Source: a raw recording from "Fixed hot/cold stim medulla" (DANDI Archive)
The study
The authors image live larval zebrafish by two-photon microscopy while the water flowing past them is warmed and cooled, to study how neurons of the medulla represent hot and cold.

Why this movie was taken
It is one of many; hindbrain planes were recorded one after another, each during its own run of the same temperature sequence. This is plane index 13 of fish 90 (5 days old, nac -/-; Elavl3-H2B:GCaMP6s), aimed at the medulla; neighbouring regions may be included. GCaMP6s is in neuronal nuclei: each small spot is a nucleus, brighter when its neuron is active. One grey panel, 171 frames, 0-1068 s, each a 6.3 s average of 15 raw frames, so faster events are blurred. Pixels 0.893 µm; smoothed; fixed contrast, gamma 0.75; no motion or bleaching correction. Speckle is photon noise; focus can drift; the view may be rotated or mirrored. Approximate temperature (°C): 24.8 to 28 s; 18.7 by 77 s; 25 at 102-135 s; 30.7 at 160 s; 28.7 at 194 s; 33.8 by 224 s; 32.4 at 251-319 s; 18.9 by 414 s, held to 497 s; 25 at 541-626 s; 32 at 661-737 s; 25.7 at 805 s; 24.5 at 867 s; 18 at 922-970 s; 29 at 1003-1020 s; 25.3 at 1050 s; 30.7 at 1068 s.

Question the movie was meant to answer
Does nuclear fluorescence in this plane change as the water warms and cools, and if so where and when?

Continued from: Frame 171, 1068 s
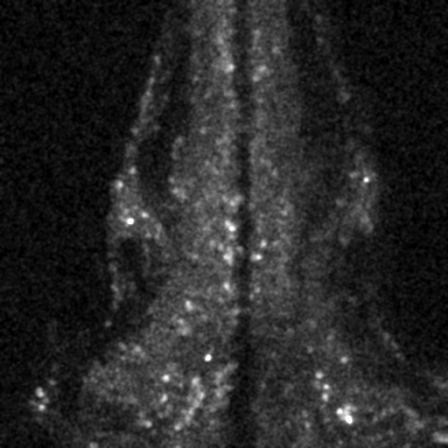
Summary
In larval zebrafish, temperature-sensing neurons pass heat and cold signals to the hindbrain, which uses them to adjust swimming. Here small broad-end nuclei on the midline string's side brighten late in each cooling (75–81, 390–427, 885–942 s) and fade, twice while the water is still cold. Each return from cold then lights a few nuclei in the lateral group on that side (106–119, 515–553, 993–1005 s), which soon dim. Oblique cells switch on when the water approaches or passes about 30 °C (157 and 653 s) and again late in the last warm hold (1024–1049 s). Broad two-sided surges follow at 220, 697 and 1030 s, and a smaller one in neutral water at 578–590 s. In hot water, activity near the midline switches between left and right; in the cold this almost stops. The tissue also slides about 7 µm along the body axis, roughly following temperature some 40 s late, and the plane changes depth, so many other changes mix firing with movement.

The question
Yes, for some cells, though depth changes limit how many. Cooling: two broad-end nuclei recur at the same positions in the first and third coolings, with weaker signals there in the second, and many small neighbours join all three. Rewarming from cold: the same four or so lateral-group nuclei light three times, and they fade at 131 and 565 s without a matching change in tissue outline. Heat: an oblique nucleus recurs in three warm periods, but it also flickers with the left-right switching. The surges at 220 and 697 s came with plane movement; those at 578–590 and 1030 s did not. No group convincingly reports steady temperature. The lateral groups merge with the medulla in other planes of this fish, so they are probably medullary rather than separate sensory ganglia.

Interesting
1. The two halves alternate in hot water, as at 282, 289 and 295 s and from 716 to 760 s. Side-to-side swings are about five times larger in the first hot period than in the cold, with the same regions taking part in both hot periods, and the tissue outline does not follow the switches. Other work finds that left-right hindbrain turning neurons alternate faster in warm water (PMC10171858). I am fairly confident of the alternation and less so that it drives turning. Tail recording with faster imaging would test it.
2. The lateral group's rewarming response is transient: at 119–131 s and 553–565 s it ends while the water stays near 25 °C. Warming from neutral water gave little or a weaker response (135–160, 626–641 s), so the cells may need prior cold. Confidence is moderate. Repeated ramps from cold and from neutral water, with depth correction and anatomical markers, would test this.
3. A few midline string nuclei stay bright at nearly every temperature, and one nucleus in the lateral group opposite is visible in much of the movie. They could be tonically active or simply contain more indicator. A co-expressed, calcium-insensitive nuclear marker and electrophysiology would separate these.

